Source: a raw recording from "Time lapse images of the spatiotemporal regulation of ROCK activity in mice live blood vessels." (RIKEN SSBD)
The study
Subcutaneous arterioles of living mice are filmed by two-photon microscopy before and after focal laser ablation, using FRET biosensors for ROCK, ERK or PKA, or a calcium sensor in smooth muscle. Some mice received drugs.

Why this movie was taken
It is one of several PKA-sensor ablation recordings; no drug is listed. Top: grey, total sensor fluorescence (structure, not activity); blue, second-harmonic signal of collagen or striated muscle (inferred). Bottom: FRET/CFP ratio relative to baseline, blue 0.8 through cyan, green 1.05 and yellow to red 1.3 (higher = more PKA activity), dim where signal is weak, grey where saturated. One optical plane, 145 x 36 µm, 39 frames 5.01 s apart, 0 to 191 s. Frames 1-10 are baseline; 11-14 are black, without images; ablation is inferred to fall in this pause, and imaging resumes at frame 15 (71 s). The sensor is not specific to smooth muscle. The ratio is uncalibrated and unreliable in burned tissue and flowing blood; focus or position changes are uncorrected and can shift it by several percent. Oblique streaks in the lumen are probably moving blood cells.

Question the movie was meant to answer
Does PKA activity in and around an arteriole change after focal laser ablation, and if so where and when?

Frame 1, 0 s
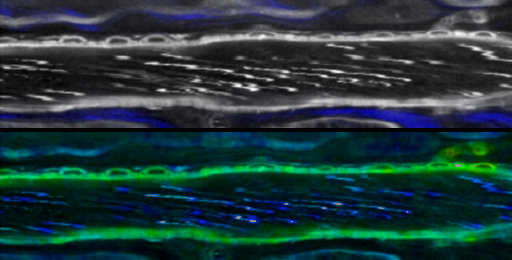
An arteriole carries blood through the subcutaneous tissue, and its wall sets the flow by changing diameter. Endothelial cells line the lumen, smooth muscle cells wrap around it, and collagen and connective-tissue cells lie outside. Cut lengthwise, the wall appears as two bands about 17 µm apart. One band is finely segmented, probably because neighbouring smooth muscle cells are cut across, and cells with dark, probably nuclear centres bulge from its outer face; these could be smooth muscle or adventitial. The endothelium is too thin to separate here.

In other arteries, Gs-coupled signals such as prostacyclin, adenosine or β-adrenergic agonists raise cAMP and activate PKA, which lowers calcium and favours relaxation; in coronary smooth muscle, PKA was shown to restrain RhoA/ROCK (PMC5344336). Ablation, which in other tissues releases ATP and prostaglandins, will test whether injury raises PKA activity, perhaps to limit constriction, or lowers it as the vessel contracts.

For now the vessel is uninjured and open, with streaks of moving blood cells spanning the lumen. The sensor ratio is even along both walls, close to 1.0, so no focus of PKA activity stands out within them. A small cell cluster outside the wall with the bulging cells reads slightly higher, about 1.05, and the surrounding connective tissue lower, about 0.9, but with an uncalibrated sensor these differences need not mean different PKA activity.

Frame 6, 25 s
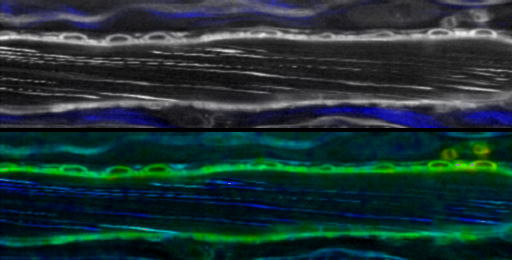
The uninjured arteriole stays open and perfused, and its wall gives no convincing PKA response over this baseline stretch. Both walls stay close to 1.0. The wall with the bulging cells creeps up by about 2 percent to 25 s, while the opposite wall stays level. A connective-tissue strand and the cell cluster outside the same wall creep up as well, by 3 to 4 percent, so the rise is not special to smooth muscle; it could be a slow change of plane, an effect of the scanning, or a cAMP change shared by that tissue.

The wall cells also appear to change shape. At 5 and 10 s some bulging cells look larger, and at 5 s the opposite wall looks thicker with a notched outer edge, yet these features largely revert by 15 s. Breathing or pulsation probably carries the vessel through the optical plane, so neither this nor the slightly wider lumen at 25 s establishes a change in smooth muscle tone.

Blood-cell streaks alternate between short and long from frame to frame, perhaps because the scan catches different phases of pulsatile flow; no lasting change in flow can be inferred.

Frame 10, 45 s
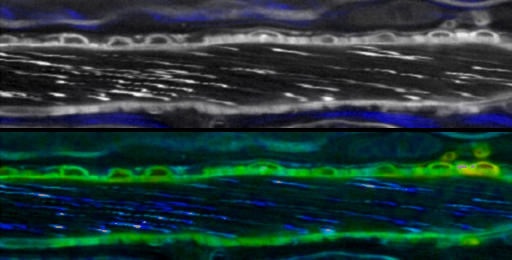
The arteriole stays open and perfused up to the last frame before the pause, while the sensor ratio keeps creeping upward along one side. The wall with the bulging cells has gone from about 0.99 at the start to 1.03-1.04 at 45 s, and a connective-tissue strand outside it from 0.90 to 0.95; the opposite wall has gained only 1 to 2 percent. Because the strand rises as much as the muscle, this looks more like drift or a shared tissue response than a smooth muscle PKA signal.

From 35 s both wall bands look thicker, and the inner face of the wall with the bulging cells sits about 1 µm further into the lumen. A slight smooth muscle contraction could do this, since a wall of fixed volume thickens as its lumen narrows. However, the bulging cells and outside collagen also change outline, and the wall looked similarly thick at 5 s, so a shift of optical plane is at least as likely.

Patches of wall beside the outside cell cluster reach nearly 1.1 at 35 and 40 s, but much of this fades by 45 s. Such patches and the slow creep set the threshold that a post-injury response must exceed.

Blood-cell streaks shorten and zigzag at 30 s, then lengthen by 35 s, consistent with briefly slower flow rather than stoppage.

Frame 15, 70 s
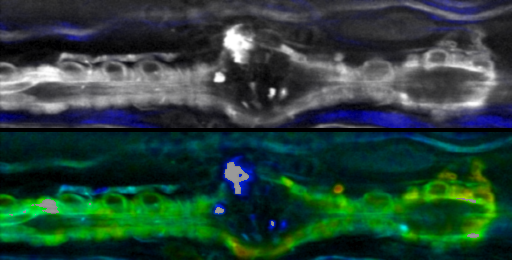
The arteriole has gone into strong constriction on both sides of a fresh wound. Smooth muscle has shrunk its outer width from about 22 to 10-14 µm, thickening the wall and nearly closing the lumen, where lengthwise lines are probably folded endothelium; a grazing plane may exaggerate the closure. Blood-cell streaks are gone, so flow has apparently stopped here. The onset fell within the pause.

The ablated segment, marked by burned material, stays wide and bulges, probably because its muscle can no longer contract. A wider pocket, about 15 µm across, also persists farther along. Bulging cells moved inward with the wall, favouring smooth muscle, and a thin, low-ratio layer, probably adventitial, was drawn in over their outer faces.

The contracted wall reads mostly 1.0 to 1.05. Compared with the last baseline frame, the wall with the bulging cells is about 3 percent lower and the opposite wall about 3 percent higher, so no clear PKA fall accompanies constriction, though a small or early one could be missed. Calcium and ROCK probably drive it. The wall opposite the burn reads higher, typically 1.1 and up to about 1.15, perhaps a local PKA rise, but tissue damage and displacement could mimic it.

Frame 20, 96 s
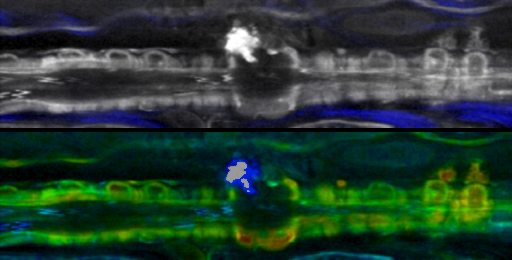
The arteriole begins to relax within half a minute, but unevenly. On the wider side, a short way from the wound, its outer width recovers from about 14 to 17 µm and a clear lumen has reopened by 96 s. Directly beside the wound it regains only about 14 µm, and the narrow side about 12-14 µm. As the neighbours widen, the injured segment's funnel-shaped ends become abrupt steps, consistent with a passive segment between muscle that is letting go. The far pocket does the opposite: it shrinks from about 15 to 9 µm and loses its lumen by 85 s, which suggests late contraction there, although the plane may also have shifted.

Bright bodies lie in the reopening lumen at 75-80 s, tilted opposite to the streaks of baseline flow. That may be slow backflow, perhaps pushed by the closing pocket, but elongated cells at rest could lie this way too. Short zigzags at 90-96 s show that movement has restarted, probably slowly.

The sensor ratio climbs with relaxation, to about 1.05-1.1 along the wall and 1.15 to 1.2 opposite the burn. PKA may be helping the muscle relax, perhaps through locally released prostaglandins or adenosine. However, the connective-tissue strand that crept up during baseline rises again by a similar amount, so much of the wall change may be a field-wide response or imaging drift.

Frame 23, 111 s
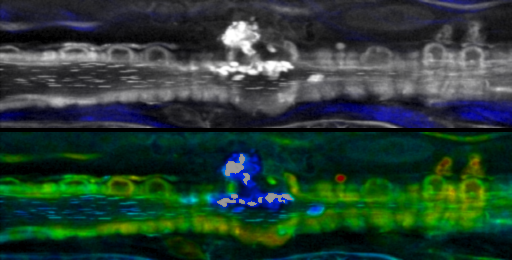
Blood flow returns through the wounded arteriole, and the injured wall begins to collect material, probably a platelet plug. At 101 s only a few slow, zigzagging cells move in the lumen; by 106 s long streaks run through the injured segment, and by 111 s many short ones fill the reopened side. A single bright body lies in the injured lumen at 106 s; five seconds later, clumps line the burned wall along about 23 µm, with another body beyond the wound. Platelets are known to adhere rapidly to exposed collagen, so restored flow could have supplied them. Leukocytes or displaced burn debris remain possible, and the clumps' low, partly saturated ratio cannot be read as low PKA.

Away from the wound, the wider side holds at about 16-17 µm. Directly beside the wound it narrows again, from about 14 to 11 µm, and the clear lumen seen there at 96-101 s fills with wall signal, from renewed constriction or a shift of plane. The lumen past the wound stays narrow. The wall keeps its modest rise, about 1.06-1.08, while the wall opposite the burn eases slightly to about 1.1-1.15. One small cell or fragment outside the wall climbs toward 1.3, an isolated change.

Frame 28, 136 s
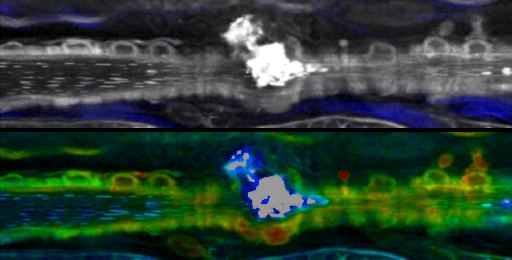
The injured arteriole builds a plug inside its wound, most likely of platelets. Clumps lining the burned wall thicken by 116-121 s, then reach across the lumen in a compact mass about 12 µm deep by 131 s, leaving little visible passage along the opposite wall. The burn outside barely moves as this mass grows, which favours cells captured from blood over displaced debris. The sensor is not muscle-specific, so packed platelets could carry their own bright signal; leukocytes may contribute.

Blood cells keep moving up to the plug, so the plane shows no complete block. By 136 s a tail points into the narrow side and separate bodies lie farther along, perhaps shed fragments; this suggests flow from the wider side.

The two sides diverge. The wider side keeps relaxing, to about 17-18 µm, while the stretches next to the wound stay near 11 µm, so constriction is now confined to the neighbourhood of the injury. The wall's ratio drifts to about 1.08-1.11, and opposite the burn it climbs again, to about 1.18 with patches near 1.25, reversing the earlier fade. Platelet or endothelial mediators could sustain PKA there, but damage or optical drift remains possible. The plug's saturated ratio is unreadable.

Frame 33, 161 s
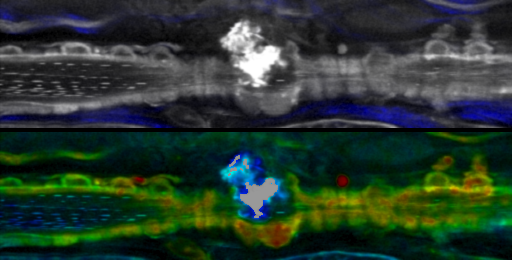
The platelet-like plug proves unstable: it grows, breaks, and starts to rebuild. At 141 s loose pieces reach the opposite wall, but by 146 s the portion pointing into the narrow side is gone and the bright mass within the lumen has shrunk by about half. Blood cells cross the reopened wound lumen at 146-151 s, so part of the mass was probably carried off by flow from the wider side, although no departing fragment is caught. A core stays anchored to the burned wall, then extends across again by 161 s, leaving few blood cells visible in the gap. Shedding of this kind is a normal feature of laser-induced platelet thrombi in mouse vessels (PMC6899896).

The wall on the wider side of the wound forms a tighter neck, down to about 10 µm, and the narrow side reaches about the same, while the wider side farther off opens to 17-19 µm. The injured segment bulges more sharply between the two necks, suggesting renewed constriction beside paralysed muscle; a plane shift could exaggerate it.

The narrow stretches beside the wound read about 1.12-1.15 and the wall opposite the burn about 1.2, above the open wider side at about 1.1. If this is PKA, it may counteract constriction without yet reversing it; thicker or grazed tissue could contribute.

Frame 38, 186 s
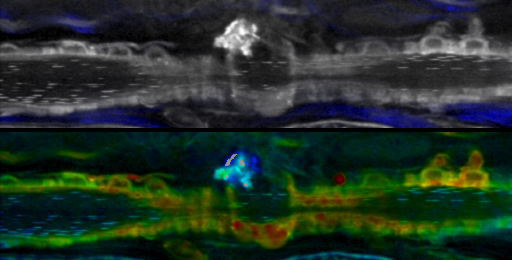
The plug regrows, tears from the burned wall, jams in the narrow side and clears, restoring flow. It bridges the wound by 166 s and fills the injured lumen by 171 s, while single bright bodies lie farther along the vessel, perhaps fragments or leukocytes. At 176 s its bulk is wedged in the narrow neck, which strengthens the case for flow from the wider side. Blood cells on the wider side go from short dashes to longer streaks, then isolated rounded bodies, so blood nearly stalls. By 181 s the mass is gone, probably carried downstream, and slanted streaks show cells moving again; dense short dashes return by 186 s. Short dashes therefore probably mean faster flow.

The downstream vessel follows the blockage. While the plug is jammed its far segment narrows to about 10 µm and loses its lumen; by 181-186 s that segment is 17-19 µm wide with a clear lumen, and the narrow stretch has opened from about 9 to 14 µm. A change this fast, tied to release of the jam, suggests that returning blood pressure distends the wall, though muscle relaxation or a plane shift could contribute.

The wall opposite the burn holds at about 1.2, with patches at 1.25, and the neighbouring narrow walls at 1.13-1.15. If this reflects PKA, it outlasts the plug, but tissue damage and drift remain alternatives.

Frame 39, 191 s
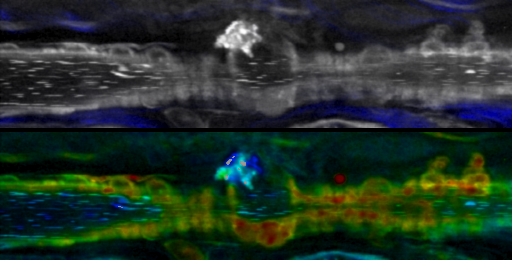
The arteriole stays perfused in the last frame: dense short blood-cell dashes run through the wider side and the wound, and no plug spans the injured lumen. Two larger, low-ratio bodies appear in the blood. The one beyond the narrow stretch could be a shed platelet fragment or a leukocyte. The one near the entrance to the neck, if flow comes from the wider side, arrived from upstream and so probably did not come from this plug.

The downstream lumen fills with faint wall signal and the vessel's outer width there shrinks by about 2-3 µm. That could be recoil or renewed constriction after the distension, but outside cells also change outline, so a plane that grazes more wall is at least as likely.

The wall opposite the burn holds at about 1.2 with patches at 1.25, and the narrow wall past the wound now reads nearly 1.2, partly from the altered plane. Overall, the ratio rises gradually after constriction and is highest near the injury, consistent with local PKA activation. On the wider side, however, the wall with the bulging cells has risen no faster than it already did before the injury, so drift and damage leave this unproven.

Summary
Smooth muscle around an arteriole sets its diameter and flow, while injury can also recruit a plug from the blood. Through the 0-45 s baseline the vessel stayed open and perfused, with wall ratios near 1.0 but creeping up by about 5 percent along one wall. By 70 s, after the inferred ablation, muscle on both sides of the wound had constricted strongly, outer width falling from about 22 to 10-14 µm, and visible flow had stopped. The injured segment stayed wide, probably because its muscle could not contract. Partial relaxation followed by 96 s, and flow returned by 101-111 s. The wider side then kept opening, to about 18-20 µm, while the stretches beside the wound narrowed again to about 10 µm by 161 s. Material, probably platelets, lined the burned wall, extended across the lumen by 131 s, broke at 146 s and regrew by 171 s. It jammed in the narrow side at 176 s and cleared by 181 s, after which the narrow side widened. At 191 s blood crossed the wound. The wall ratio rose gradually, and was highest near the injury.

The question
Partly. The sensor ratio rises after injury, consistent with PKA activation, but a slow rise was already under way. At 70 s most of the constricted wall reads 1.0-1.05 and the wall opposite the burn about 1.1. By 111 s the wall is near 1.06-1.08. By 161 s the narrow stretches reach 1.12-1.15 and the wall opposite the burn about 1.2, where it stays to 191 s with patches at 1.25. On the wider side, the wall with the bulging cells and a strand outside it climb no faster after injury than during baseline, so their rise is weak evidence. The facing wall, nearly level before, the narrow stretches and the wall opposite the burn rise faster than before, so they carry the case. Another strand stays low throughout, but it may carry too little sensor to rule out drift. In three other recordings with no listed drug the ratio also rises after ablation: strongly in two, which also crept upward at baseline and read 5-7 percent lower just after the pause, and modestly in one, which was nearly level beforehand and later partly faded. A PKA rise is therefore probably recurrent but variable, and a brief initial fall is possible. Wall thickening, plane shifts and damage could contribute, the pause hides the onset, and there is no unablated or PKA-blocked control.

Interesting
1. The wall opposite the burn has the highest sustained wall ratio, although it bulges and appears unable to contract. Injured but living cells could be receiving local prostaglandin or adenosine signals, or damage could distort the sensor. Confidence in PKA activation is low to moderate; a phosphorylation-dead sensor, PKA or cyclooxygenase inhibition, and a viability dye would test this.

2. The plug grows, breaks, regrows and clears within about 70 s. Shedding is normal in laser-induced platelet thrombi of mice (PMC6899896), and weak anchoring or rising flow force could explain it. Its instability is clear, its platelet identity only probable; platelet labelling, platelet depletion and faster volume imaging would test it.

3. Constriction persists only beside the wound, and there the ratio is higher than on the wider, relaxing side. PKA may oppose persistent ROCK- or calcium-driven constriction, though thicker tissue could bias the ratio. The sudden opening of the narrow side when the plug cleared suggests that blood pressure, as well as muscle signalling, sets its width. Confidence is low; paired PKA, ROCK and calcium imaging, with PKA inhibition and measured diameter, would test whether PKA promotes relaxation.

